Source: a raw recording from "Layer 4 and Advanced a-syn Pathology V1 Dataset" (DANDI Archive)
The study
Alpha-synuclein preformed fibrils, which seed Lewy-like aggregates, were injected into mouse primary visual cortex (V1). Neuronal calcium was then imaged in vivo to follow layer 4 activity (3-6 months after injection) and, in other mice, activity at an advanced stage of pathology.

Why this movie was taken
It is one of many recordings, not chosen for its content. Live Scnn1a-Cre:GCaMP8s mouse 1303, V1, 6 months after injection; whether it got fibrils or was a control is not stated. The run is labelled DG, read as drifting gratings; stimulus times are not stored. Two-photon imaging; GCaMP8s, mainly in layer 4 excitatory neurons, brightens when they fire and does not label aggregates. Left: fluorescence, fixed contrast. Right: same field, dF/F over each pixel's 30th percentile in the clip, black 0% to white +147%; fine speckle is noise, embossed edges are tissue motion. 150 frames, 0.4 s apart (four 10 Hz raw frames averaged), 0-59.6 s; excerpt of raw frames 763-1362 of 1500. Frames were rigidly aligned (shifts up to 6 px) and smoothed; bleaching was not corrected. Scale unknown; the picture may be rotated or mirrored.

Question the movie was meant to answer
Which cells in this field change in calcium signal during the run, when, and are any changes shared between cells?

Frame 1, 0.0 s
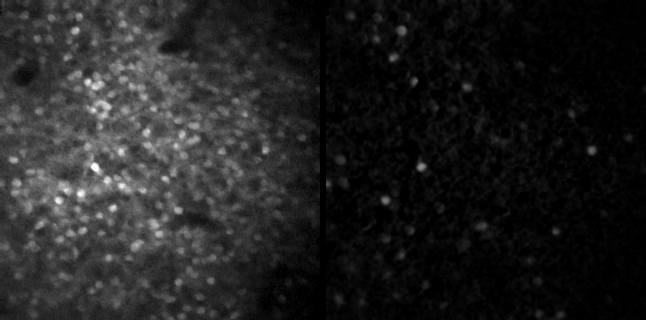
Layer 4 excitatory neurons of mouse V1 fill this field, small cell bodies packed closely in a haze of GCaMP8s-bearing dendrites and axons, with dark gaps that are probably blood vessels crossing the plane. In V1 generally, these cells receive visual input from the thalamus and also excite one another, while unlabelled inhibitory neurons keep their firing brief and selective. Spikes open voltage-gated calcium channels; calcium binds GCaMP8s, which brightens within tens of milliseconds and dims as pumps and buffers clear the calcium. At 0.4 s per frame, single spikes blur into a summed response. The run asks which cells respond, and whether they do so together, as gratings presumably drift past; fibril-seeded synuclein could alter that balance, but this animal's treatment is unknown.

At the start the network is sparsely active. Of the hundreds of visible somata, only a dozen or two rise above their own low-activity baseline, scattered among silent neighbours, and the neuropil between them stays near baseline, so no broad input volley is evident. The strongest is a soma that is also among the brightest in raw fluorescence. Many other bright somata show little dF/F, so their brightness probably reflects high indicator expression or resting calcium, not current firing.

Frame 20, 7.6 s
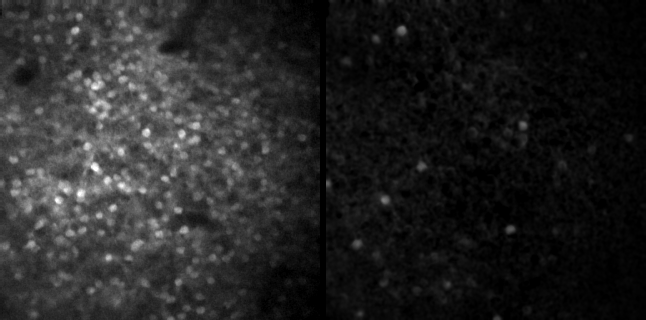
Activity passes from one small set of layer 4 neurons to another, while most neighbours stay near baseline. One soma flares at 0.8-1.2 s, fades by 2.4 s and is lost by 4.0 s. A soma near the field's upper edge is active in most frames and is the strongest of the interval, more than doubling its signal by 2.8 s. Two well-separated somata, one beside the probable vessel in the lower half of the field, are quiet at 5.2 s, strong together at 6.4 s and clearly dimmer by 7.6 s. Such rises probably reflect brief spike bursts, then calcium clearance and dye unbinding.

Some cells return. The strongest soma at the start and a nearby neighbour both fall silent by 5.2 s and are up again at 7.6 s, though the neighbour is already faintly active at 6.4 s. Similar tuning or common input could explain this, as could chance.

Neuropil rises by about a tenth across the field near 2.4, 6.0 and 7.6 s, and falls back between the last two within a second. Brief shared input is therefore possible, although the relief across all cells at 2.4 and 4.0 s shows that tissue motion adds to the earliest of these.

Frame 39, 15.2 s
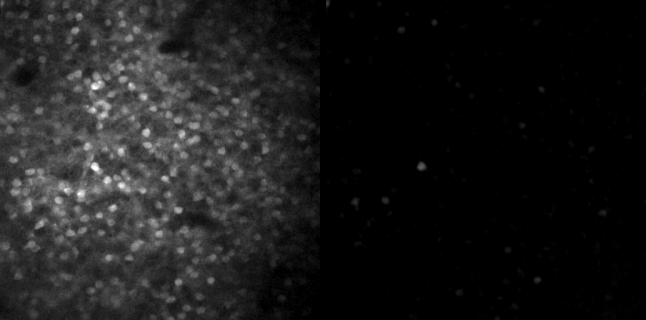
The layer 4 network goes quiet, then a scattered group of neurons becomes active within about a second, together with a field-wide rise in neuropil. The somata active at 7.6 s fade to near baseline by 10.0 s. Neuropil then jumps by about 16% in one 0.4 s frame, at 10.4 s, and by 11.2 s a dozen or so somata are up, some near the upper edge, others in the left and lower parts of the field. This is the clearest shared rise so far. Summed calcium in dendrites and axons would produce such a jump if a common input, perhaps visual, reached the whole field.

The cells then diverge. Several, including one soma seen only at 11.2 s, drop out by 12.8 s. One near the lower edge stays strong at 12.8 s and dims through 15.2 s, probably because it keeps spiking, since GCaMP8s normally decays faster than that. One soma that is among the brightest in raw fluorescence rises with the group to a first peak near 12 s, sinks by about half at 13.2 s, and climbs again to 14.8 s. It is still the strongest cell at 15.2 s, so it has probably fired at least twice. The second climb overlaps another one-frame neuropil rise, at 14.4 s, that few other somata join. The relief at 12.8 s is motion.

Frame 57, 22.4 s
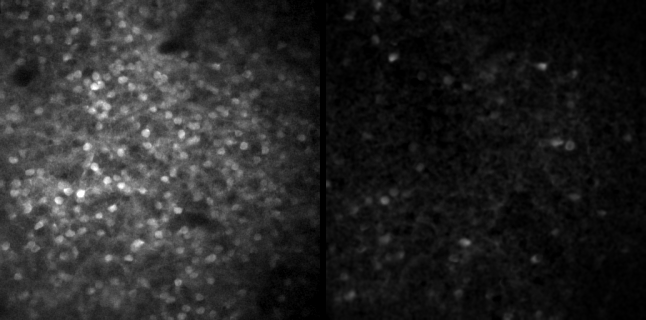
Layer 4 neurons now fire in repeated, overlapping groups rather than once each. The bright soma that led at 15.2 s dims through 17.6 s, surges to its strongest at 18.8 s, stays high at 20.0 s and is weak again by 22.4 s. The surge means new spiking, since calcium clearance alone could only lower the signal. A soma near the upper edge joins it at 18.8 s, and several in the lower left brighten by 20.0 s.

By 21.2 s most have faded, but at 22.4 s the upper soma and one in the lower part of the field rise again. On the far side a previously quiet soma brightens beside one already active; its ring shape fits GCaMP8s being excluded from the nucleus.

Neuropil lifts with each group, by about 16% between 18.0 and 18.8 s and again in one frame at 22.4 s. Cell outlines stay unchanged across these steps, whereas a focus shift should alter them, so shared input to dendrites and axons is the likelier cause. Sudden lifts have now come at 10.4, 14.4, 18.4 and 22.4 s, about 4 s apart, as regularly repeated gratings would produce. An extra lift at 15.6 s shows that this is not the only drive.

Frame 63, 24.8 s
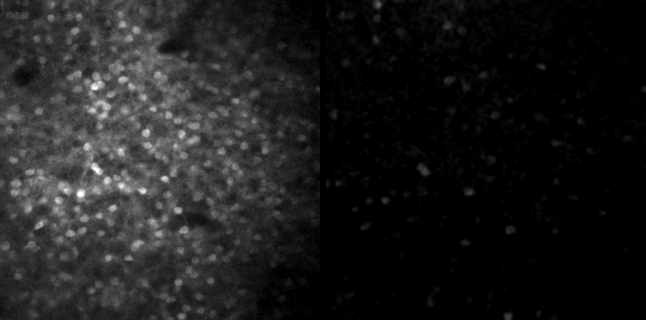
Within one bout of shared input, layer 4 activity is handed on cell by cell. Neuropil stays raised from 22.4 to 24.4 s while individual somata start and stop beneath it. The upper soma and the far-side pair that were up at 22.4 s fade, the ring-shaped cell within about a second. In the lower left, one soma peaks at 22.8 s and declines slowly, while two close neighbours peak only at 23.6 s and soon dim. Nearer the middle, a soma rises at 22.8 s, and by 24.0 s a cell touching it has joined, so the two persist as a pair. A soma at the lower edge switches on by 23.6 s, and another beside the lower vessel appears only at 24.8 s.

These staggered onsets probably reflect different tuning or response timing. Neighbours could excite one another, but calcium this slow cannot show it. At 24.8 s neuropil drops by about a tenth in one frame, with no change in cell outlines, and most somata weaken with it. This fits a common input ending after about two seconds better than a focus shift.

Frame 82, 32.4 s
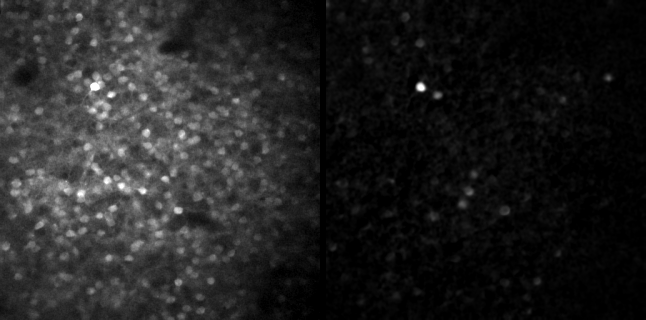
Layer 4 activity narrows to a few neurons, almost dies out, then restarts in different cells. Two lower-left somata rise at 26.0 s with a field-wide neuropil lift. One reaches its plateau by 26.4 s and the other climbs until about 28 s, joined by only one member of the touching pair; the other stays low, so contact did not keep the two coactive. All three are weaker by 28.8 s and faint at 30.0 s. One lower-left soma lingers at 31.2 s, probably from continued or renewed spiking.

Neuropil lifts again at 30.0 s, about 4 s after the last lift, and within one frame, by 30.4 s, a soma in the upper-left cluster flares. It is at the top of the dF/F range by 31.2 s and stays there at 32.4 s, suggesting a sustained burst. A thin process leading from it also brightens, probably a dendrite in which backpropagating spikes admit calcium. Its close neighbour follows by 31.2 s but dims first, consistent with shared input and different spike output. Farther off, a soma near the middle fades as two near it become clearer. Tissue motion at 31.2 s makes the weaker rises uncertain, but not the main flare. The repeated interval of about 4 s strengthens the case for regular visual drive.

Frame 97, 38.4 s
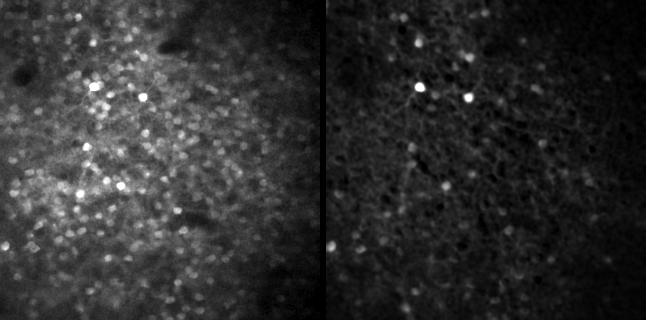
Layer 4 shifts from a few active neurons to a larger, partly shared group, while one cell is driven again and again without returning to rest. The upper-left soma that flared by 31.2 s sinks by about a third at 34.0 s, recovers fully by 34.8 s, dips again by 37.6 s and is back at the top of the range at 38.0-38.4 s. Such rebounds require new spiking, so slow calcium clearance alone cannot explain its long high state. Its process stands out again at 34.4, 35.2 and 38.4 s. Its close neighbour fades, as do the mid-field somata active at 32.4 s.

By 34.4 s a second soma nearby and one at the field's left edge have switched on, and by 35.2 s a dozen or more others have joined, mostly in the upper left, with two in the lower left. The second soma and the left-edge one both lose about half their signal or more by 37.6 s and surge again by 38.4 s, so they too respond twice.

Neuropil follows the same course: low at 33.6 s, up from 34.4 s, low at 37.6 s, up again from 38.0 s. Steps about 4 s apart, shared by somata and neuropil, point to a repeated common input. Motion adds to the lift at 38.4 s, where relief appears.

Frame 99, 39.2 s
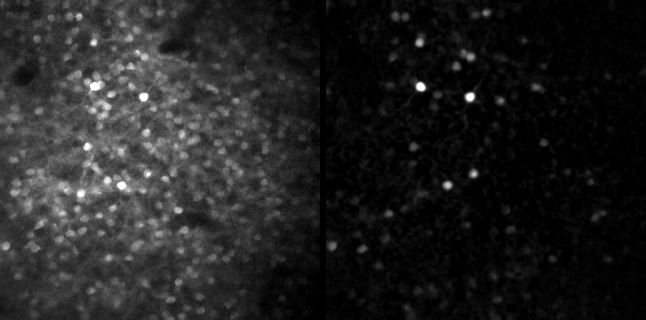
Layer 4 recruits a few more neurons while the two dominant cells keep their calcium high. One soma below the middle of the group goes from faint at 38.4 s to strong by 38.8 s, joining a neighbour that was already rising, and both hold at 39.2 s. A soma beside the second dominant cell, and one of two adjacent somata near the upper edge, also become clearer. These cells brighten while the surrounding neuropil falls, so the rises are probably new spiking rather than a focus change. They follow within a second of the neuropil lift that began at 38.0 s, forming a loose, partly shared onset that common visual drive could produce.

The first dominant soma is now more than eight seconds into its high state, and the second also stays near the top of the range. Thin processes stand out on both, probably dendrites admitting calcium as spikes backpropagate. Neuropil peaked at 38.4 s together with motion relief, so part of its fall since then is the tissue settling back, but part may be the shared input waning.

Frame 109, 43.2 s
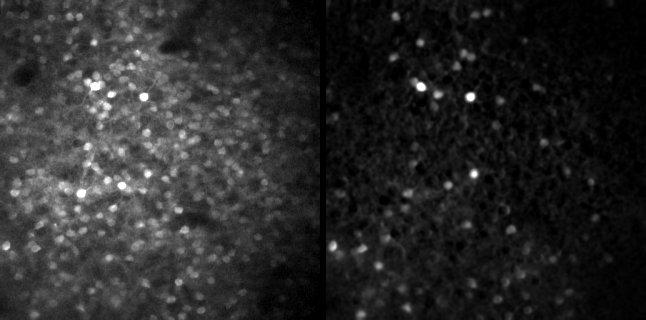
The layer 4 group recruited around 38.8 s weakens, and a fresh shared rise starts from 42.0 s, while the two dominant cells stay near the top of the range. The first has now been high for over 12 s and the second for about 5 s since its dip at 37.6 s, so repeated or sustained spiking remains the likeliest reason.

The two mid-field neighbours that were active together dim together and recover together. Both are at their lowest at 41.6 s and both rise again from about 42 s, one to its strongest at 43.2 s, the other only part of the way. Falling and returning in step suggests shared drive, with different spike output in each cell. A soma near the upper edge peaks around 40.4–41.2 s, then declines. From 42.0 s several lower-left cells rise, some of them returning, and by 43.2 s the left-edge soma is strong and two cells flanking the first dominant soma are clearer.

Neuropil also rises, by about 9% in one frame at 42.0 s and further to 43.2 s, some 4 s after the previous lift. Cell outlines do not change with it, so common input is likelier than a focus shift. Motion at 40.0–40.4 s clouds the smaller dips.

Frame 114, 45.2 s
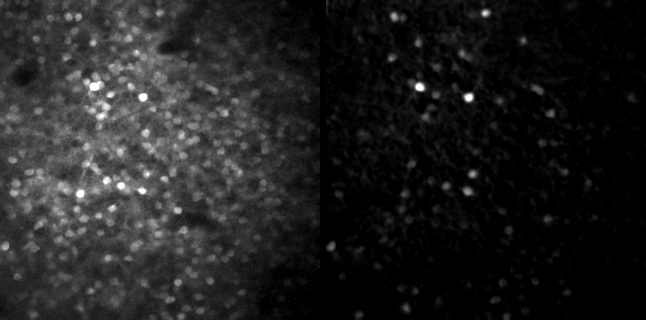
Layer 4 again replaces part of its active set, as the lower-left group fades and single neurons start elsewhere. The lower-left somata hold through 43.6 s, then dim over about a second, and the mid-field soma that was strongest at 43.2 s falls from 44.4 s. These declines probably reflect calcium clearance as firing slows.

A neighbour just below that mid-field soma is near baseline at 44.0 s, clearly on at 44.4 s and still strong at 45.2 s. Its fast onset while adjacent cells dim implies new spiking, not a focus change. One of the two adjacent upper-edge somata jumps only at 45.2 s, and a far-side soma emerges by 44.8 s. Such staggered starts suggest different tuning or timing within the same bout of input.

The two dominant cells stay near the top of the range, but the cells flanking the first fade, so its sustained state is not shared locally. Neuropil, raised since 42.0 s, drops by about a tenth at 45.2 s, most deeply in the lower half where the group has just faded. Cell outlines do not change with it, so this is probably a shared input ending rather than a focus shift.

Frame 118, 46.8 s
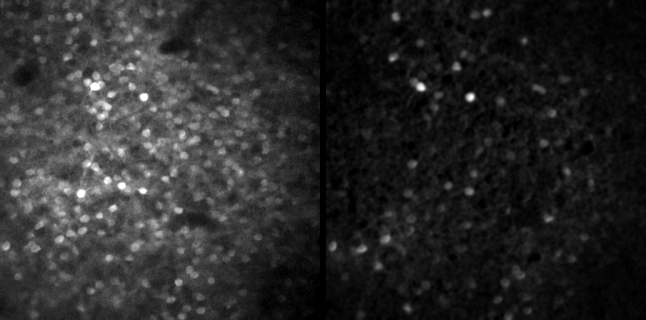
Layer 4 passes through a lull of about a second, then restarts across the field within one 0.4 s frame. Most weakly active somata fade by 46.0 s and stay low at 46.4 s, and the neuropil falls with them. The two dominant cells also dip, the first by about a third and the second by about a quarter, and partly recover at 46.8 s. They remain far above their neighbours, the first now for over 15 s.

At 46.8 s three lower-left somata brighten together, in the region where a group faded after 43.6 s. A soma near the top and the quieter of the two adjacent upper-edge cells also appear. Neuropil jumps by about 20% in the same frame, one of the largest single steps so far, while cell outlines stay as they were. A common input reaching the whole field, roughly 4-5 s after the previous one began, explains these joint rises better than returning focus. The upper-edge cell that jumped at 45.2 s has dimmed, and the mid-field soma strongest at 43.2 s weakens despite the lift, consistent with calcium clearance as its firing slows.

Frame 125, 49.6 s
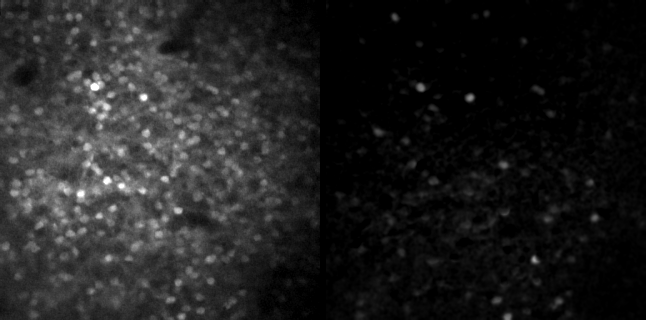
The two neurons that dominated layer 4 are finally coming down, probably because their firing is slowing. The first is still high at 47.2 s and is dimmer by 48.0 s, after over 15 s up. The second holds at 48.0 s and falls by 48.8 s. Both declines begin while neuropil is still high, before it falls away at 49.2–49.6 s, so they are not simply part of the field-wide drop. Neither cell reaches baseline. The staggered falls could reflect waning shared drive, but motion at 48.0 s blurs their exact timing.

The lower-left group peaks around 47.2–47.6 s and is nearly gone by 49.2 s. A close neighbour of the first dominant soma brightens and fades along a similar course.

Other cells start meanwhile: one at the lower edge is strong by 47.6 s and persists, a mid-field soma appears at 49.2 s, and another lower soma flares at 49.6 s. Rising while neuropil falls, the last two probably reflect new spiking of their own.

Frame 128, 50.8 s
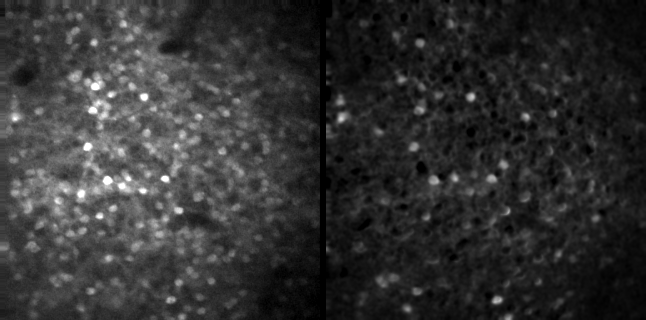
Layer 4 leaves its lull through a staggered, partly shared onset lasting about a second. At 50.0 s a loose group of mid-field somata and one farther toward the far side brighten. By 50.4 s two of the mid-field cells are already fading, while another strengthens and a neighbour joins it. Others start near the middle, at the left edge and in the lower left, and by 50.8 s one more mid-field soma is strong. Successive onsets with some early dropouts suggest common drive, perhaps visual or arousal-related, with each cell spiking on its own schedule.

The formerly dominant soma in the upper-left cluster keeps falling even as the background rises, so its decline is probably real; the more isolated one holds at an intermediate level, suggesting continued spiking. The lower soma that flared at 49.6 s is almost gone by 50.4 s, consistent with a brief burst.

Strong motion relief at 50.8 s makes the neuropil lift and weaker rises uncertain, and the left-edge signals could be partly tissue shifting into view.

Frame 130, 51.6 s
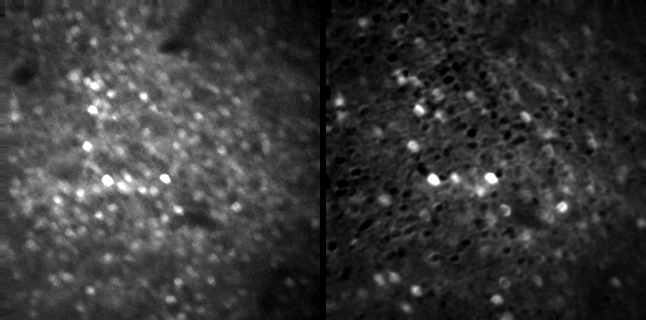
A small mid-field group in layer 4 intensifies together while several cells from the preceding onset drop out. Two somata already active at 50.8 s strengthen by 51.2 s and reach the top of the range at 51.6 s. A soma lying between them strengthens over the same frames, and another just below one of the pair becomes clear by 51.2 s. Beyond the lower vessel, a far-side soma goes from faint to strong across the same two frames. A soma in the upper-left cluster also rises. These near-simultaneous rises suggest shared drive reaching a scattered subset, though not necessarily direct coupling.

Neuropil is now at its highest of the run, about a quarter above its usual low level. The tissue is displaced and smeared at the same moment, so movement-related arousal may be adding to any visual drive.

Meanwhile a mid-field neighbour of the pair is faint by 51.2 s and blurred almost out of sight at 51.6 s, and two somata nearer the top fade. The smear makes these fades uncertain. Many silent somata stand out dark, mainly because they stay near baseline while the neuropil around them brightens.

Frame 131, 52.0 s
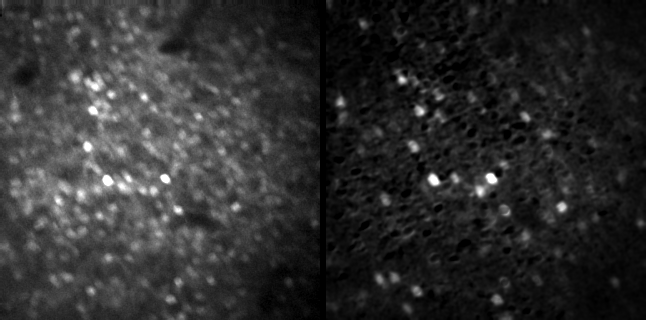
The mid-field group in layer 4 holds its activity but does not spread, and its members begin to diverge. The two leading somata stay at the top of the range, so any further rise or small drop in them would be hidden. The soma just below one of them also holds while the surrounding neuropil falls, which suggests continued spiking, whereas the soma lying between the pair dims. A small soma just above the same leading cell, blurred almost out of sight at 51.6 s, becomes clear again. It is the neighbour already active at 50.8 s, so its apparent fade was probably tissue displacement at least in part, not silence. Adjacent cells still differ in output even if they share drive.

Elsewhere a soma in the upper-left cluster brightens, while both formerly dominant cells weaken, the isolated one included. The far-side soma beyond the vessel stays active but slightly dimmer. The tissue is still smeared in this frame, so these modest declines are uncertain. The dark somata across the field are mostly silent cells near their own baseline, outlined by neuropil that is still raised.

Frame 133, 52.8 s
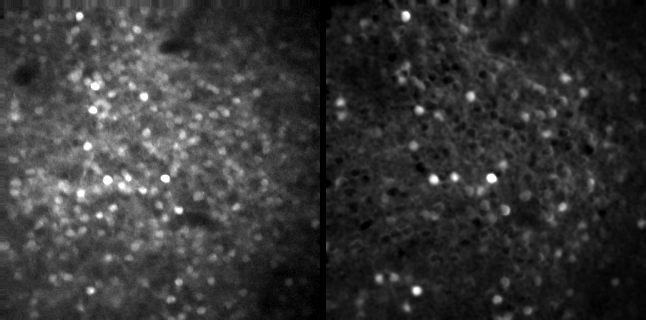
Layer 4 hands activity to other cells, both within the mid-field group and beyond it. The soma lying between the two leaders, which had dimmed, rebounds strongly at 52.8 s, while the soma just below one leader fades over the same interval. One leader stays at the top of the range and the other weakens slightly. Opposite changes in such close neighbours point to separate spike outputs, since a focus or background shift would tend to move them together.

The isolated formerly dominant neuron starts again. It was at its weakest at 52.0 s, roughly a third of the display range, and it brightens in two steps to more than double that by 52.8 s. This cell is therefore excitable and being driven anew, not merely clearing calcium from its earlier long episode. A soma near the upper edge jumps from near baseline to strong within one 0.4 s frame, probably a burst onset, and a lower-left soma also intensifies. These scattered rises could share visual drive or arousal, since neuropil stays high throughout.

The far-side soma beyond the vessel weakens meanwhile, consistent with less firing. Cells also look sharper as the tissue settles, so the weaker far-side rises remain uncertain.

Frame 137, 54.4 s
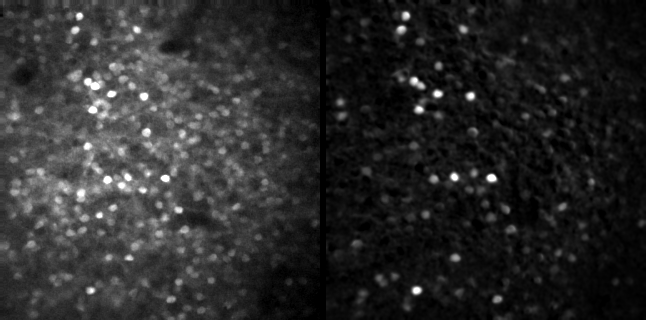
Layer 4 builds a compact group of active neurons in the upper-left cluster through staggered onsets lasting about a second, and both formerly dominant neurons belong to it. The isolated one returns to the top of the range at 53.2 s, with its thin process standing out again. The first dominant soma begins to rise in the same frame and peaks at 53.6 s. By 53.6 s two more switch on, one very strongly: the close neighbour that had accompanied the first dominant cell's original flare. By 54.0 s a cell touching the first dominant soma joins, while another already active soma intensifies. Most hold at 54.4 s, but one dims early. Reactivation of the same neighbours suggests shared drive, perhaps similar tuning, with separate spike timing; mutual excitation is possible but unresolved here. The background falls as they rise, which favours new spiking over a focus change, although motion at 54.0 s blurs the weaker changes.

Near the upper edge one soma peaks at 53.2 s and fades as another brightens by 54.0 s. In the mid-field row, one leader keeps falling while the other and the soma between them stay near the top, so their outputs continue to separate.

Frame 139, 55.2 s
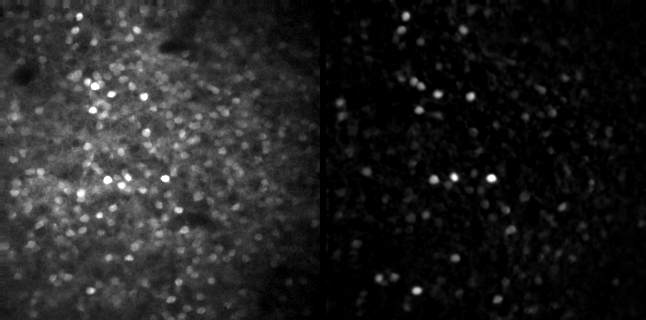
The compact upper-left group in layer 4 winds down almost together, less than a second after it was complete. All its members dim progressively from 54.4 to 55.2 s, both formerly dominant cells included. In the touching pair, the partner that was stronger falls faster than the first dominant soma, so the two end nearly equal. Neuropil declines in step across the whole field, without a change in cell outlines. A shared decline of this kind suggests that a common drive is ending and calcium is being cleared. The two upper-edge somata dim as well, one more than the other.

Other neurons resist or reverse this trend. In the mid-field row, the leader that had been falling recovers modestly by 55.2 s, while the other leader and the soma between them stay near the top of the range. In the lower left, one soma brightens by 54.8 s and its close neighbour is clearer by 55.2 s. Rises while neuropil falls favour renewed spiking in these few cells.

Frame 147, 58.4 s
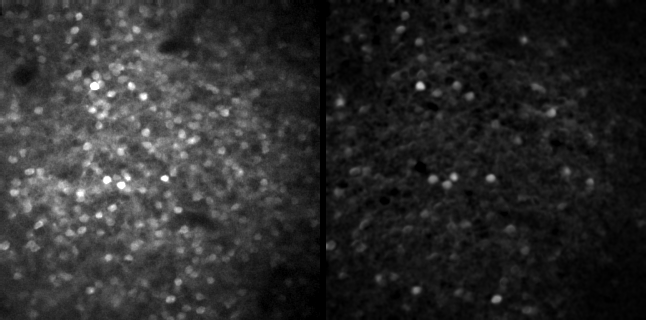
Layer 4's longest-running mid-field cells slowly lose calcium while neurons in the upper-left cluster take up activity separately. The two mid-field leaders and the soma between them stay strong through 56.8 s, then dim over the next second or so, the left-hand leader least. Such gradual falls suggest that firing is tapering rather than stopping abruptly.

In the touching upper-left pair, the first dominant soma doubles its signal between 55.6 and 56.0 s and stays bright, while its partner fades. A nearby soma, absent at 55.6 s, also switches on by 56.4 s, then weakens. Contact again does not impose shared output.

At 58.4 s a soma just below the mid-field row, a far-side soma and one at the lower edge brighten, and neuropil jumps by about a fifth everywhere in the same frame. This is probably a new shared onset driven by common input. Silent somata appear dark mainly because they stay near baseline while the neuropil around them brightens, so they are no sign of a focus change.

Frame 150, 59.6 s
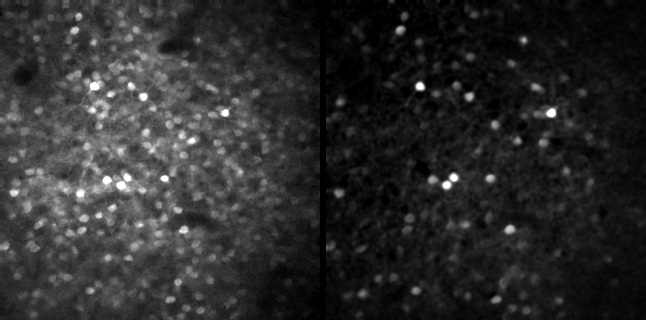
Layer 4 ends the excerpt in a staggered, partly shared onset, which confirms new spiking in cells that began to rise at 58.4 s. The soma just below the mid-field row jumps to the top of the range by 58.8 s, and a thin process below it briefly stands out, probably a dendrite admitting calcium. The far-side soma rises with it and reaches the top by 59.2 s, and a soma beside the lower vessel comes up over the same frames. The soma between the two leaders follows, peaking at 59.6 s, while both leaders rise only modestly. The lower-edge soma holds the level it reached at 58.4 s.

The first dominant soma climbs towards the top of the range by 58.8 s, its third major episode, and the isolated second one strengthens steadily to 59.6 s. One soma near the upper edge also strengthens and another far-side cell emerges. Neuropil stays raised after its jump without rising further, so focus alone is unlikely to produce these separate climbs. Common visual drive or arousal could recruit this scattered subset. Without stimulus times the drive remains inferred, and any effect of synuclein cannot be judged.

